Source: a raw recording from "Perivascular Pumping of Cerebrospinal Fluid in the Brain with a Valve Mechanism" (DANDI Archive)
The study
The authors image penetrating branches of the middle cerebral artery in living mice by two-photon microscopy, at 0 and 100 µm depth. They ask how arterial wall motion could pump cerebrospinal fluid along the spaces around these vessels.

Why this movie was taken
It is one of many recordings, from several mice and two depths, made to study functional hyperemia, the blood-flow response to neural activity. It was not chosen for what it shows and may be uneventful. This is mouse 314, a female C57BL/6JRj aged 87 days, recording 5, at 0 µm (the upper plane). FITC dye in the blood makes vessel lumens bright, so their width reports vessel diameter; the vessel wall and surrounding fluid are not labelled. The single grayscale panel has the penetrating artery in cross-section (round profile near the centre) with other vessels around it. Baseline is 0 to 30 s, whisker air puffs 30 to 60 s (protocol timing), no stimulus 60 to 89 s. Each of the 178 frames averages 57 raw frames (about 0.5 s), so heartbeat pulsation is not resolved. Contrast is fixed, the picture is enlarged 3x, and motion and bleaching are uncorrected. Comb-like edges are a scan artefact. The scale is not recorded; orientation may be rotated or mirrored.

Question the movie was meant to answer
Does the artery's diameter change around whisker stimulation, and if so, when and by how much?

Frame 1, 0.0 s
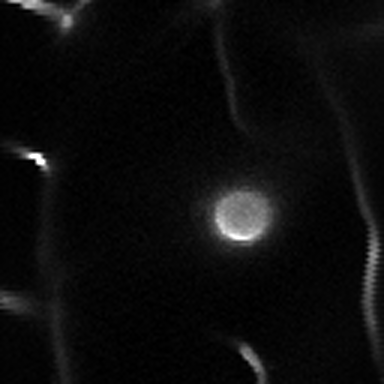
The penetrating artery dives from the brain surface into the cortex, carrying blood from a middle cerebral artery branch to the capillaries below. FITC in the plasma fills its lumen, cut here almost straight across as a round profile. Around the lumen, unlabelled and therefore dark, should lie the endothelium, a ring of smooth muscle, the fluid-filled perivascular space and astrocyte endfeet.

Smooth muscle normally holds such arteries partly constricted. In other work, active neurons, interneurons, astrocytes and endothelium send signals that lower muscle calcium, so the vessel dilates and feeds the tissue. The whisker puffs will test whether this artery does so; a widening lumen would push its wall outward into the perivascular space, which is how it could move cerebrospinal fluid.

At this first moment of baseline, the artery is open and perfused, several times wider than the microvessels nearby, which run in and out of the focal plane. Its plasma signal is stronger along part of the rim than in the core, probably because red cells exclude dye and travel centrally, leaving a plasma-rich layer at the wall, although a tilted wall could add to the asymmetry. One frame gives a starting diameter but cannot show how much tone the muscle holds or whether it is steady.

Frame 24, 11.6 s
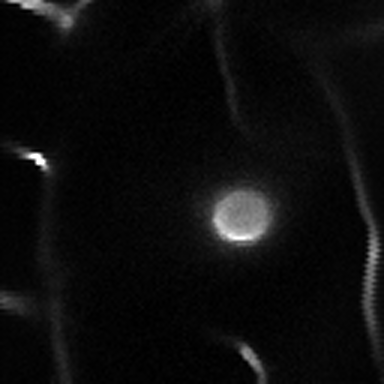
The artery holds a nearly steady calibre through this stretch of rest, so its smooth muscle is probably keeping an almost constant level of contraction. By 11.6 s the lumen is only about 1% wider than at the start, mainly on one side, with a very slow drift and no dilation. Frame-to-frame scatter is about half a percent, so this sits within ordinary variation. Small spontaneous swings in tone (vasomotion) are common in cortical arteries and could produce it, but so could a slight focal shift, since some microvessel segments change a little in brightness while their courses stay put.

The stronger plasma signal stays on the same side of the artery throughout. Central red-cell flow alone should give an even ring, so this lasting asymmetry favours an obliquely cut wall, or flow skewed by an upstream bend, more than my first note suggested. With no puffs yet, this near-constant lumen is the reference for later changes.

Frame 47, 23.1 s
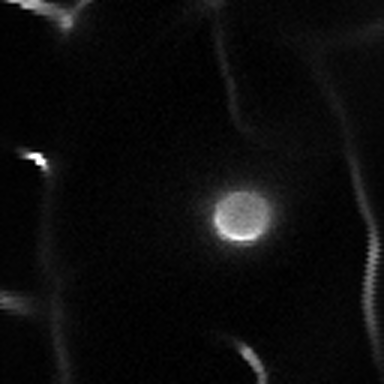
The artery's smooth muscle still seems to be holding its resting tone: the lumen stays round and is only about 1% narrower at 23.1 s than at 11.6 s. Over the first 24 s the diameter varies by about half a percent around its mean, with no sustained constriction. If real, the small decrease roughly undoes the slight widening noted earlier, as weak vasomotion would, and it argues against a slow drift in calibre before the puffs.

The nearby microvessels keep their courses and mostly flicker in brightness from moment to moment, which fits noise, blood-cell passage or a slight focal shift better than a shared change in blood flow. From about 15 s the brightest capillary segment repeatedly dims along one limb of its bend; passing red cells could contribute, but 0.5 s averaging hides individual cells. The artery's resting diameter is therefore known to about one percent, and a response of two percent or more that lasted should be recognisable.

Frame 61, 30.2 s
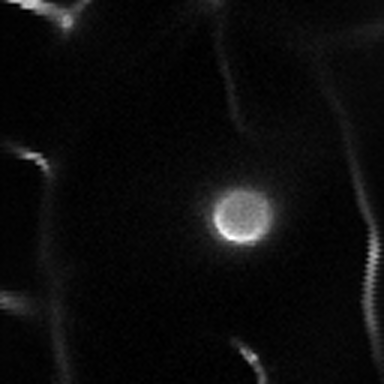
The artery begins to relax before the whisker puffs have had time to act. Its lumen starts to widen at about 24.6 s, is nearly 3% above its resting width by 27.7 s and stays near there to 30.2 s, about 4% wider than at 23.1 s. The early resting scatter was only about half a percent and the rise is shared by both axes, so it is probably real, though small. It is probably spontaneous: smooth muscle lowering its tone a little, as in vasomotion or a brief arousal, which would nudge the wall toward the perivascular space. Other recordings from this study also show swings of 3–4% before any puff. Puffs are only just starting at 30.2 s, so this is not a whisker response. It does mean that later widening must be judged against both the quiet first 24 s and this raised starting point.

The bright capillary bend dims, recovers and dims again, and the curved segment beyond the artery turns faint and patchy at 29.7–30.2 s. Uneven passage of red cells or slight movement through the focal plane could do this.

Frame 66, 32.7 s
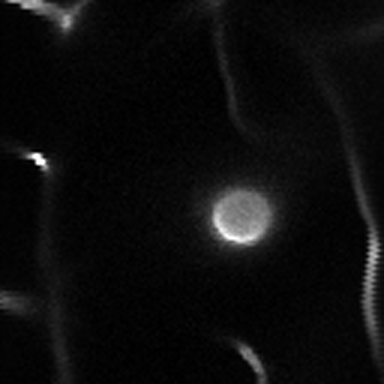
The artery has not clearly added to its dilation in the first 2.7 s of the whisker puffs. Its lumen stays about 3% above resting width, the level reached before the puffs, and is only starting to creep upward by 32.7 s. This does not rule out a normal response: arteries in other recordings of this protocol begin to widen about 2–3 s after the nominal puff start, and onset times vary widely between vessels in mouse barrel cortex (PMC8270975). The smooth muscle may therefore simply not have reacted yet.

Two capillary segments change instead: the corner of the bend brightens sharply by 30.7 s and stays bright while its limb fades in and out, and the curved segment beyond the artery loses its patchiness, brightens, then fades again. Fewer red cells displacing plasma would raise the FITC signal in this way. However, the bend already fluctuated during baseline, and a small movement at puff onset could shift the focus, so this is not evidence of a neurally driven flow increase.

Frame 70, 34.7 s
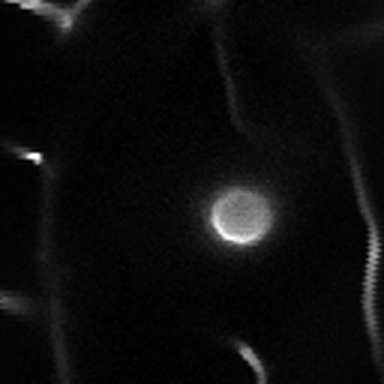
The artery is now dilating during the puffs. Its lumen climbs from about 3.5% above resting width at 32.7 s to about 5.5% at 34.7 s, with the quickest step between 33.7 and 34.2 s. Resting scatter was about half a percent, so this is a real widening, although more than half of it had developed before the puffs. The added step of 2–3% comes about 4 s after the nominal puff start, close to when arteries in other recordings of this protocol widen by 6–14%. A modest whisker response riding on an already relaxing artery is therefore likely, but a continuing spontaneous rise could look similar. One wall moves out much more than the opposite one.

The capillary bend changes too. Its plasma signal dims and spreads at 33.2 s, then by 33.7 s concentrates beside the corner, which stays darker through 34.7 s. A slow or briefly held blood cell could exclude dye at the corner next to a plasma-rich gap, though a steeply running capillary would also be sensitive to tiny axial movements. A long vessel beyond the artery has also brightened by roughly 15%.

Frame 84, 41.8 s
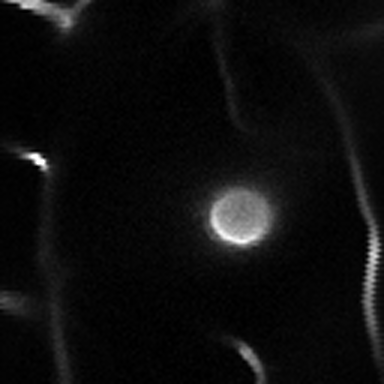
The artery dilates in a second, faster step nearly 12 s into the puffs, so its smooth muscle is losing tone again while stimulation continues. After reaching almost 6% above resting width at 35.7 s, the lumen slips back to about 4% by 40.2 s. It then widens to about 8% by 41.8 s, most of it within one second and along both axes. The brief partial relapse followed by a sharp rise suggests a new dilating drive rather than slow creep. In awake mice, 30 s of whisker puffs gave an early peak within 5 s and then a progressive later dilation (PMC9780254). The two-step course here resembles that only loosely, and a bout of movement or arousal could add a step of this kind.

The long vessel beyond the artery brightens in parallel and the microvessel nearest the artery sits slightly displaced, so some tissue movement or focal shift may contribute. More distant vessels stay in place, though, and opposite arterial walls move apart. The dark capillary corner refills with plasma by about 35 s and stays bright to 41.8 s, so its darkening lasted only one to two seconds.

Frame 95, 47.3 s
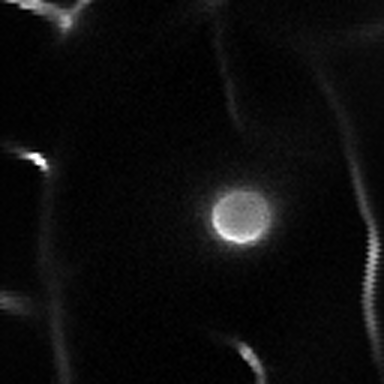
The artery reaches its peak dilation of the puff period and then starts to regain tone while the puffs continue. The lumen is widest at 42.3–42.8 s, about 9% above resting width. It then narrows smoothly to just under 5% by 47.3 s, on both axes. The smooth muscle is therefore contracting back from a relaxed state and has not dropped below its resting calibre; the artery is still dilated.

A rise of about two seconds followed by a slower fall is typical of a transient release of muscle tone that outlasts its trigger only briefly. Fading neural or behavioural drive despite continued puffs (adaptation) is a likely reason, but neither was recorded. Outward wall movement would first have squeezed the perivascular space, which would now be refilling; in other work, penetrating arteriole dilation and perivascular shrinkage go together (PMC9941497).

The long vessel beyond the artery is about a third brighter than at rest around the peak, at unchanged width. Altered red-cell content or a slight focal shift could do this. The capillary corner stays plasma-bright, so its earlier darkening has not recurred.

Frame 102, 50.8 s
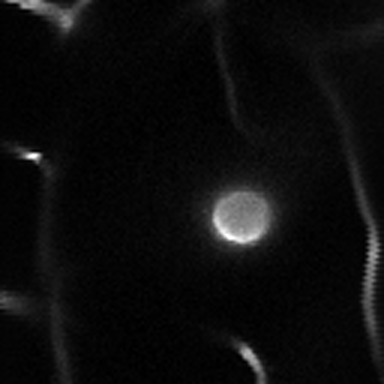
The artery's smooth muscle continues to regain tone almost 21 s into the puffs, so the dilation is fading although stimulation goes on. The lumen narrows from just under 5% above resting width at 47.3 s to about 2% at 50.8 s, without a plateau. About four-fifths of the peak dilation seen at 42–43 s has now been lost, half of it within about 5.5 s of the peak. The inward wall movement would let the perivascular space widen again, but that space is unlabelled. Sustained puffs therefore do not hold this artery open, unlike the progressive dilation reported in awake mice during 30 s of whisker stimulation (PMC9780254).

The capillary corner also changes. Its plasma-bright bend thins slightly from about 49.3 s, then at 50.8 s the corner darkens abruptly, leaving the signal just beside it, much as at 34.7 s. A blood cell slowing at this tight turn could again be excluding dye. The long vessel beyond the artery stays somewhat brighter than at rest, so a lasting small focal shift remains a rival, and one frame cannot decide.

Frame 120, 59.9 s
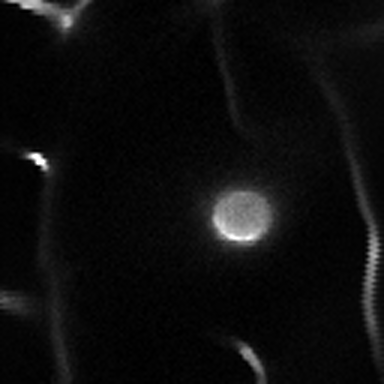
The artery ends the puff period back at its resting calibre. The lumen finishes narrowing by about 52.5 s and then stays about 1% above its early resting width, apart from a small swing to about 2% at 58.3 s. Smooth muscle has therefore restored its tone while puffs were still being given, so the dilation during stimulation was transient, with little slow wall movement over the last seven seconds. Adaptation of the sensory response or the end of a bout of arousal or movement could explain this; the movie records neither.

The long vessel beyond the artery remains about 15% brighter than at rest although the artery has returned to its resting width. Whatever brightens that vessel, blood content or focus, does not by itself widen the arterial lumen, which supports a real change in arterial diameter earlier in the puffs.

The dark capillary corner is plasma-bright again by about 52 s and stays so, while one limb of the bend fades now and then. The corner's second darkening was thus as brief as the first, which fits a blood cell passing slowly through the bend rather than lasting obstruction; a transient focal shift is still possible.

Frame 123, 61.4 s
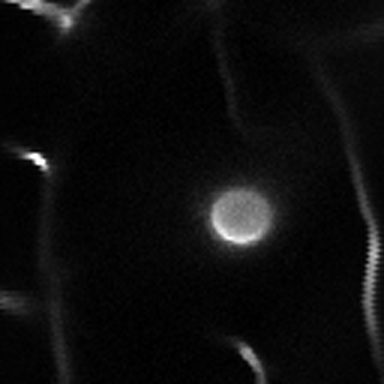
The artery starts to dilate again just as the puffs end. The lumen is unchanged at 60.4 s, then over the next second widens by about 6% along both axes, keeping its shape. Opposite walls move apart, though unequally, and this is far above the resting scatter of about half a percent, so the smooth muscle is probably losing tone quickly and pushing the wall toward the perivascular space.

The fast rise from a resting calibre resembles the step at 41–42 s during the puffs. The timing alone does not show a cause: this could be a response to the puffs stopping, a late effect of stimulation, arousal, movement or spontaneous vasomotion. Puff timing is known only from the protocol.

A focal shift is a weaker rival. Neighbouring vessels hold their positions, and the long vessel beyond the artery brightens only slightly and had been bright earlier without arterial widening. The capillary bend stays plasma-bright throughout.

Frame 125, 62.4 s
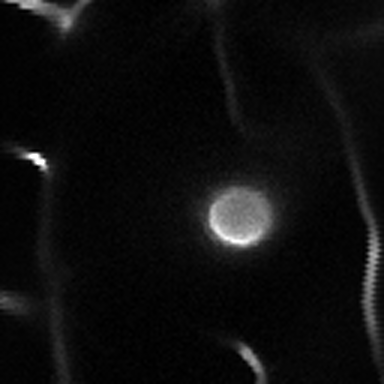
The artery keeps dilating: its smooth muscle gives up more tone through the second second after onset. The lumen widens by a further 4% along both axes between 61.4 and 62.4 s and is still growing in the last frame. It has gained almost 10% in diameter since 60.4 s and stands nearly 11% above its early resting width, slightly more than the 9% peak during the puffs.

Opposite walls move apart while distant vessels keep their positions and widths, so dilation is much better supported than a focus change. One wall moves out several times further than the opposite one, so the surroundings may resist unequally or the nearby tissue may shift a little. The outward movement would squeeze the perivascular space if the surrounding tissue yields little, but the fluid is unlabelled.

The cause is open. Two deeper recordings from this mouse also show widening that starts at about 59 and 61 s, whereas arteries in two of three other mice show none there. That favours an event linked to the end of the puffs in this animal, such as arousal or movement, over chance vasomotion, but three recordings are few.

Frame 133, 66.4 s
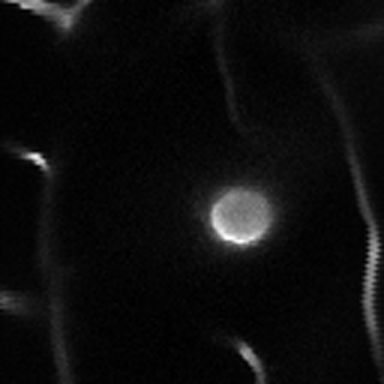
The artery's smooth muscle is regaining tone, so the dilation after the puffs now looks like a brief pulse rather than a lasting rise in calibre. The lumen stays near its peak until about 64 s, then narrows gradually; at 66.4 s it is about 4% narrower than at 62.4 s along both axes. A little over two-fifths of the widening has been undone, leaving the artery about 5–6% wider than at 60.4 s.

Opposite walls draw in, which suggests real narrowing. The quick rise and slower fall match the shape of the pulse that peaked at 42–43 s during the puffs, so the same kind of event probably produced both: a sudden loss of muscle tone followed by slower recontraction. A short arousal or movement event, or a renewed neural response, would fit; vasomotion, which cycles at around 0.1 Hz in other work, is less obvious as an explanation because the two peaks are about 20 s apart. The wall would first squeeze the perivascular space and then let it widen again; the fluid's response is not visible. The capillary bend flickers in brightness, as before.

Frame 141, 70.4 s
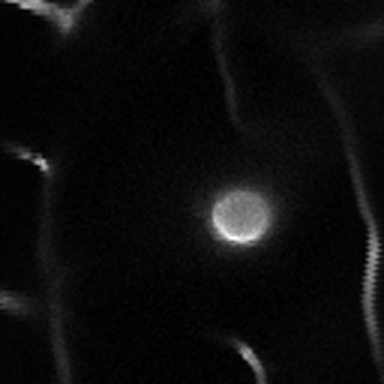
The artery's smooth muscle continues to regain tone, taking back most of what was left of the post-puff dilation. The lumen narrows by a further 3–4% along both axes between 66.4 and 70.4 s, with no abrupt step. That leaves it about 2% wider than at 60.4 s, so the excursion so far is about two seconds of widening and eight of narrowing, with half of the gain lost about 5 s after the peak. The pulse during the puffs fell just as slowly, which fits smooth muscle recontracting at its own pace after the drive has gone. The near-complete reversal argues against a lasting change in tone, but does not separate vasomotion from a brief arousal or movement event. The wall would now be drawing inward, letting the perivascular space widen again.

The capillary bend dims by 68.9 s, brightens at 69.9 s and breaks into patches at 70.4 s. With neighbouring vessels nearly unchanged in position, uneven spacing of blood cells and plasma is likely, rather than a response to the artery.

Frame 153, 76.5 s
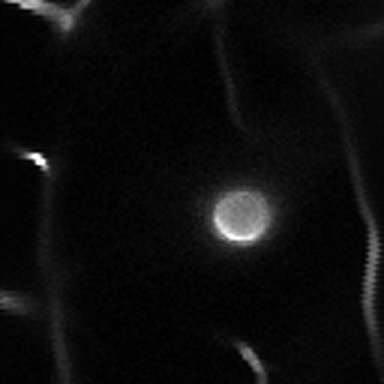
The artery's smooth muscle has settled back to its resting tone, with the post-puff pulse now over. The lumen loses its last 2% between 70.4 and 72 s and is then flat to 76.5 s, within about 1% of its early resting width. It neither undershoots nor widens again. Regular vasomotion near 0.1 Hz would probably have begun another widening by about 70 to 72 s, so the absence of one leans slightly toward separate triggered events, such as brief arousal or movement. Vasomotion is often irregular, though, so this is weak evidence. With the wall nearly still, slow displacement of perivascular fluid should be minimal. The long vessel beyond the artery has also faded back toward its resting brightness.

The capillary bend keeps changing independently: its corner is dark at 71.4 s, refills with plasma by 72.4 s, dims at 75.5–76.0 s and is bright again at 76.5 s. Repeated brief gaps beside a steady artery fit blood cells passing unevenly through the turn, although small axial movements could still contribute.

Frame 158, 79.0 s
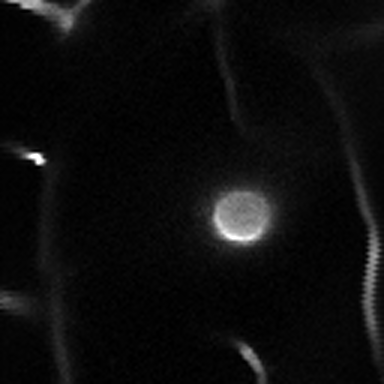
The artery's smooth muscle is holding its resting tone. From 76.5 to 79.0 s the lumen stays within about 1% of its early resting width on both axes, with no trend. About 17 s after the post-puff peak no further widening has followed, so the two clear dilations, one during the puffs and one just after them, are not part of a continuing regular rhythm. Irregular vasomotion remains possible. With no measurable slow wall movement, there is little sign of slow perivascular fluid displacement.

The capillary bend again changes alone. At 77.0 s the limb on one side of the corner turns dim and patchy while the corner keeps its plasma signal. The limb refills over the next second, and from 78.0 s the short stretch just beyond the corner stays fainter. Uneven blood-cell passage fits the brief gap; the more lasting loss could equally be a slight focal shift. Flow direction is not resolved here, so it is unclear which limb feeds the turn.

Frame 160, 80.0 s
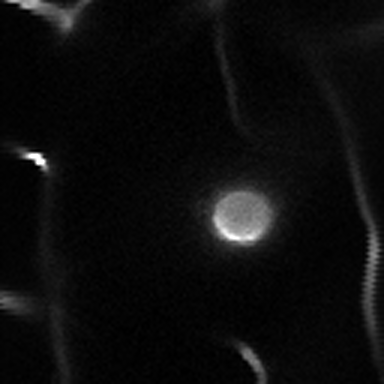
The artery's smooth muscle stays at resting tone, about 19 s after the puffs ended. The lumen differs by less than 1% between 79.0 and 80.0 s and is no wider at 80.0 s than at 78.5 s, so no new relaxation has begun. Changes this small lie within the ordinary scatter of the resting artery, and any push on the perivascular space is negligible.

The capillary signal extends back around its corner by 80.0 s, so the faint stretch just beyond the turn has refilled with plasma. With the artery steady, this fits blood cells clearing the bend, or a slight return of focus, rather than a flow change set by the artery upstream. The neighbouring microvessels keep their courses.

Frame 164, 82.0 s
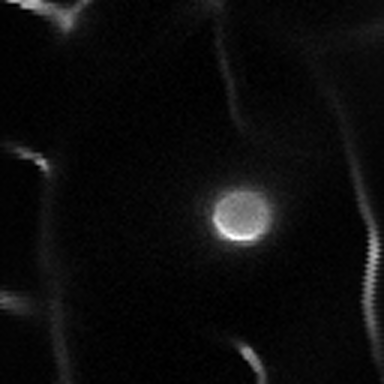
The artery remains at resting tone. From 80.0 to 82.0 s its lumen eases by under 1% and stays within about 1% of the early resting width, so its smooth muscle shows no sign of another relaxation. The two dilations, in the middle of the puffs and just after them, remain the only large excursions. Any slow push on perivascular fluid would be very small.

The capillary bend stays plasma-bright through 81.0 s, then dims and breaks into patches by 81.5 s, with only partial refilling at the corner by 82.0 s. This abrupt change beside a steady artery fits blood cells displacing plasma in the turn. Neighbouring vessels also flicker slightly in brightness, so a slight focal shift may contribute.

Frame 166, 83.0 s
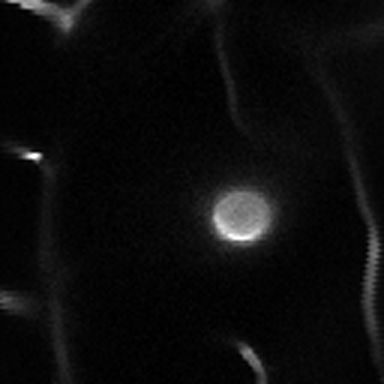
The artery's smooth muscle is holding its tone: the lumen keeps its 82.0 s width to within half a percent through 83.0 s, close to its early resting calibre. Little slow push on perivascular fluid is expected.

Blood filling in the capillary bend changes instead. By 82.5 s plasma signal is concentrated in a short, very bright stretch beside the corner, while the corner itself goes dark, and this pattern is almost unchanged at 83.0 s. Cells moving steadily would blur within each 0.5 s average, so the sharp, lasting edge suggests a blood cell held briefly at the turn, with a cell-free plasma gap beside it. Similar patterns at 34.7 and 50.8 s make this corner a probable point of resistance. The long vessel also dims slightly, so a small focal shift may contribute, but it would less readily explain such strong local brightening.

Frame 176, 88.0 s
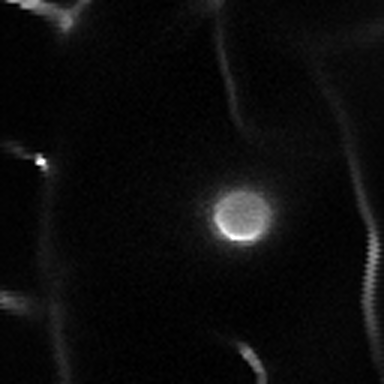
The artery's smooth muscle is still holding resting tone as the recording nears its end. The lumen drifts down by less than 1% from 83.0 to 88.0 s and sits at its early resting width. The movie therefore shows a small rise that began before the puffs, a dilation during them that peaked about 9% above rest at 42–43 s and had gone by about 52 s, and a second pulse of nearly 11% at 62.4 s that had gone by about 72 s. The artery clearly can dilate, but its timing across one trial cannot be tied to the puffs with certainty; arousal, movement and irregular vasomotion remain possible. Slow push on perivascular fluid was probably confined mainly to those excursions.

The dark capillary corner refills with plasma by 83.5 s and stays mostly bright through 87.0 s, with one short dimming at 85.0 s, so any held blood cell moved on within about a second. At 88.0 s the pattern reverses: the corner stays bright while the stretch beside it dims. Blood cells could now be displacing plasma there, but this shifting position weakens my case for the corner as a fixed point of resistance, and a slight focal shift remains possible.

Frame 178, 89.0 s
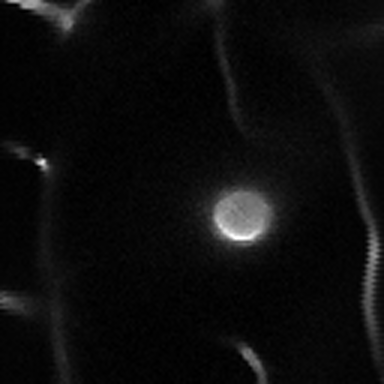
The artery's smooth muscle holds its resting tone to the end of the recording: the lumen changes by less than 1% between 88.0 and 89.0 s and ends within about half a percent of its early resting width. That is 27 s after the post-puff peak, without another dilation. The artery widened by about 9% during the puffs and by nearly 11% just after them, each time returning to the same calibre, so its muscle resets to a stable tone. This single trial cannot say how much of either pulse was a stimulus response and how much was arousal, movement or irregular vasomotion. Repeated trials with the animal's movement recorded would be needed.

In the capillary bend, the corner's plasma signal dims slightly, while the stretch beside it stays faint and patchy. Shifting blood-cell spacing could do this beside a steady artery, but a small focal shift is an equal possibility.

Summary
Smooth muscle tone sets the calibre of this penetrating artery, and relaxation would push its wall into the perivascular space. FITC plasma reports the lumen only. For the first 24 s the diameter was steady to about half a percent. It then rose to about 3% above that level before the puffs could act. During the puffs it widened to almost 6% at 35.7 s, slipped back to about 4%, then jumped to a peak of about 9% at 42–43 s and returned to rest by about 52 s while the puffs continued. From 60.4 to 62.4 s it widened again to nearly 11% and was back by about 72 s, staying at resting calibre to 89 s. Both large pulses rose in about two seconds and lost half their size in about five, so muscle relaxed quickly and recontracted slowly. Distant vessels stayed in place, so movement across the field does not explain them. Heartbeat pulsation and perivascular fluid were not seen. A bright capillary bend repeatedly lost and regained plasma signal, independently of the artery.

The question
Yes, the diameter changed around stimulation. Against 0–24 s it was about 3% wider at puff onset, 5–6% at 34–36 s, about 9% at its puff-period peak (42–43 s), about 1% at 53–60 s and nearly 11% at 62.4 s, just after the puffs. The exact peaks depend on how the edge is defined, by about one percentage point either way. A whisker response is likely for part of the widening at 34 s, because arteries in five other recordings of this protocol widen from about 32–33 s, by 6–14%. It is not proven, since this artery was already relaxing. The 42 s step and the post-puff pulse have less certain causes: late stimulus response, arousal, movement and irregular vasomotion remain possible. Behaviour was not recorded, and puff times come only from the protocol.

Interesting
1. The artery dilates again just as the puffs end. Two deeper recordings from the same mouse also widen at about 59–62 s, while two of three other mice show no new widening then. I am confident of the widening and moderately confident that it recurs in this animal; its cause is open. Repeated trials with varied puff durations, recording pupil, movement and neural activity, would test it.

2. The dilation collapses during continued puffs, although 30 s of whisker puffs produced progressively growing dilation in awake mice elsewhere (PMC9780254). Adaptation of the sensory drive or a passing arousal event could explain this. The collapse is certain, the reason is not. Imaging neuronal and astrocyte calcium beside the artery would separate them.

3. One side of the wall moves out about four times further than the opposite side in both pulses, and it belongs to the part of the rim with the stronger plasma signal. Uneven surrounding resistance, an oblique cut or a small local tissue shift (the nearest microvessel is slightly displaced) could contribute. The asymmetry is clear in the movie; a truly uneven wall motion is tentative. Motion-corrected volumes with labelled wall and perivascular fluid would decide.

